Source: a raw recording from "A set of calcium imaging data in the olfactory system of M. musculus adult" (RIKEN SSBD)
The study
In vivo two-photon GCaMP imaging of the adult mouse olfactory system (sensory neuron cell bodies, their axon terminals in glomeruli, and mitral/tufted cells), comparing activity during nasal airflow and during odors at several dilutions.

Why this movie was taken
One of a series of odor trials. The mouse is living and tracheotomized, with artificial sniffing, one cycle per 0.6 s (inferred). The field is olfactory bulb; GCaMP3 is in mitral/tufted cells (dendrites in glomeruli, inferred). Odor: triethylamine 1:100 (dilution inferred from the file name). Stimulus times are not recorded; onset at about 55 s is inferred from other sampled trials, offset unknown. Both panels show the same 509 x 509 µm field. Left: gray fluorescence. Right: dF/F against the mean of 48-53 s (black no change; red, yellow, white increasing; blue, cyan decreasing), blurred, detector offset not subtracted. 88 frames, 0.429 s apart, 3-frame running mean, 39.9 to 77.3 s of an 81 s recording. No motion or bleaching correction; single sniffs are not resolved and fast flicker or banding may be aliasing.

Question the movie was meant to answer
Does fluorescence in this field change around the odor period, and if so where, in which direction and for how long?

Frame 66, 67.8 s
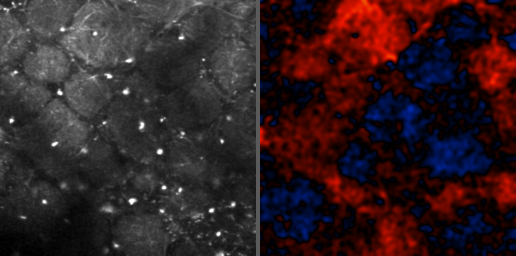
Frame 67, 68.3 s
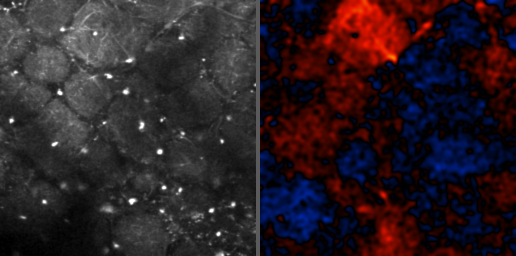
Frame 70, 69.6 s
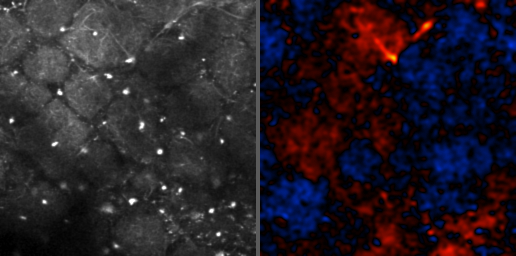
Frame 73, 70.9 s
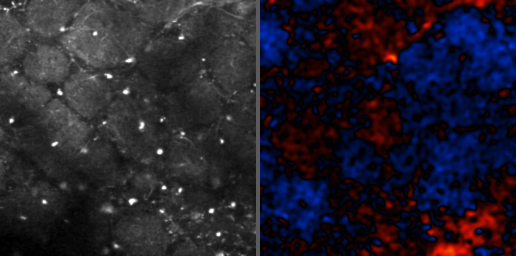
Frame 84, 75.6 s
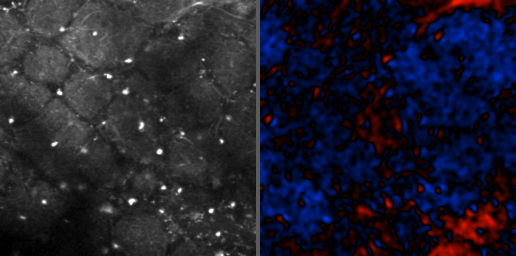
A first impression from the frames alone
Suppressed neighbours part company at release: one rebounds, the others stay low. The left central tufts go from about 5% below baseline to above it within about 1 s of the shared drop. They then refill their outline repeatedly until about 76.9 s. The right central tufts, suppressed more deeply over the same period, never clear, and the smaller glomerulus also stays low. Similar suppression therefore ends in different ways. Possible reasons are rebound from released inhibition in one glomerulus, slower inhibition or longer receptor silencing in the others, or odor lingering at only some receptors. The notes say the left central rebound recurs in all three trials.

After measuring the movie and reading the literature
One silenced odor glomerulus overshoots when odor ends
In three of three repeat trials in one mouse, a smell-relay cluster that dims during an amine odor jumps above its starting brightness within about one to two seconds of the response ending, while two dimmed neighbours do not, although how far those neighbours truly recover is uncertain.

Mitral and tufted cells are the bulb's output neurons, and their dendrites fill ball-like glomeruli, one per odorant receptor. During triethylamine most glomeruli here brighten, but some dim. The first reader proposed that dimmed neighbours diverge at release.

First, what is missing: no air-only switch, receptor-terminal recording, varied odor duration or focal stack exists here, so the cause cannot be tested. The source paper could not be read.

The overshoot is real. The left central glomerulus sits about 9-12% below baseline in odor and, near 68.2 s, rises as strongly excited glomeruli fall. It then stays 5-7% above baseline in 20-21 of 21 late frames, in three of three trials. A search of 1444 patches found 116 suppressed in all trials; the 24 that later brightened in all trials all lie on this glomerulus. It also fluctuates more after release, though slow scanning makes the rhythm uninterpretable.

The neighbours are less certain. The right central glomerulus, equally bright at baseline and suppressed by 10-15%, stays 7-10% low with no frame above baseline. But out-of-focus light from excited tissue adds signal during odor and vanishes at release. Subtracting it fully leaves the right glomerulus at -3.9, -5.9 and -0.2%, and the small one at -4.2, -8.3 and -0.9%. So 'stay low' holds in three of three raw trials but two of three after correction. The small glomerulus's further fall at release is probably this haze.

The overshoot looks stronger in the glomerulus's left half, but the bias is no larger than in many arbitrary patches, and in trial 2 the right half overshoots too. I do not claim it.

Sideways drift cannot produce the rise: a full pixel changes these regions by at most 3%. Bright puncta lose about 10% contrast after release, usually after the rise but nearly with it in trial 2, so focus may alter amplitudes. Running averaging blurs timing by about 0.4 s but cannot make a nine-second overshoot.

The best reading is an OFF response in one glomerulus's output dendrites. Released inhibition with rebound is plausible but untested; receptor silencing and recovery, residual odor or an airflow step remain possible.

OFF responses are established. Mitral cells occasionally show them in two-photon imaging (PMC4219419), and some output neurons signal concentration decrements (PMC6397952). What I did not find in print is one suppressed glomerulus repeatably overshooting beside suppressed ones that do not. That is a modest new case of a known kind, from one field and one odor.

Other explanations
(a) Focus or drift. Lateral shift is at most 0.4/0.7/1.0 px, with the larger change after about 74 s. A simulated 1 px shift changes the L left half by about 2%, the right half by up to 3% and R by under 1%, too small for the 13-20 point rise. Puncta contrast falls about 10%, mostly after L has risen in main and trial 1 but nearly together with it in trial 2; L's fluctuations do not follow it (r -0.12 to 0.11). An axial shift cannot be excluded as a contributor, especially to late dimming of R, S and upper right. About 10% as main cause of the overshoot. (b) Haze from excited out-of-plane tissue. Explains the drop of S at release and hides recovery of R and S; works against, not for, the L overshoot. Under 5% for L, substantial for R and S. (c) Receptor level: odor silences L's receptors and they rebound, or low residual odor excites them. Untested; about 30%. (d) Valve or airflow step on airflow-sensitive receptors. Untested; about 10%. (e) Sniff bursts at offset, known in awake mice (PMC3610170). Artificial sniffing is inferred here, so about 3%. (f) Slower inhibition or lingering odor at R and S: untested, and unnecessary if haze explains much of their low level.

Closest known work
Nearest: PMC4219419 (opened): two-photon imaging in mouse bulb; mitral cells 'occasionally showed off-responses' (citing Davison and Katz 2007, Kato 2012), rarely glomerular interneurons, and none in almost 1000 external tufted cell-odor pairs. Same: OFF activity in bulb output neurons. Differs: single cells, not neighbouring suppressed glomeruli compared in one field. What is left as new: one suppressed glomerulus overshooting repeatably beside suppressed ones that do not. 
PMC6397952 (opened): a subset of mitral/tufted cells signals concentration decrements, like OFF cells; spikes, no glomerular map. PMC11908152 (opened): odor-suppressed mitral/tufted glomeruli and inhibition model; passages read do not discuss rebound. PMC8059884 (opened): diverse glutamate time courses around offset; cites Balu and Strowbridge 2007 on mitral rebound discharges (title only seen). PMC5890244 (opened): sister cells of one glomerulus respond diversely, first sniff only. PMC3610170 (opened): apparent offset responses from sniff bursts. PMC13116878 (opened): glomerulus-specific basal activity partly driven by airflow, which could set what returns at release. Only keyword passages of these papers were read.

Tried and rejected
Rejected as cause of the L overshoot: lateral motion (corrected and raw agree; 1 px simulation); duplicate frames (none) and saturation (about 0.1% of pixels); detector offset (L +5 to +8%, R -7.5 to -10% after subtracting the 1st percentile); global brightening (field falls 2-7% late); depth of suppression as sufficient explanation (main L -9.4 vs R -10.1). 
Against my reading or inconclusive: late puncta-contrast loss about 10%; full haze subtraction takes R to -0.2% and S to -0.9% in trial 1; left-half bias not beyond the patch null and weak in trial 2; late map versus odor map inside L r = 0.30/-0.24/0.02; half-to-half covariation already present before odor; next-trial baselines rise about equally in L, R and the whole field, so they do not settle persistent focus shift; lower-right pixel patches also switch from dim to bright in all trials, but among drift-prone puncta and not in the patch test. 
Projection/averaging/excerpting: single plane, no projection; the 3-frame running mean blurs timing by about 0.4 s and correlates frames but cannot make a 9 s overshoot; the 48-53 s baseline does not create it, since a 35-frame baseline gives the same sign; the excerpt ends at 77.3 s, so the return to baseline is not seen; blur and colour scale belong to the right panel, not used for traces.

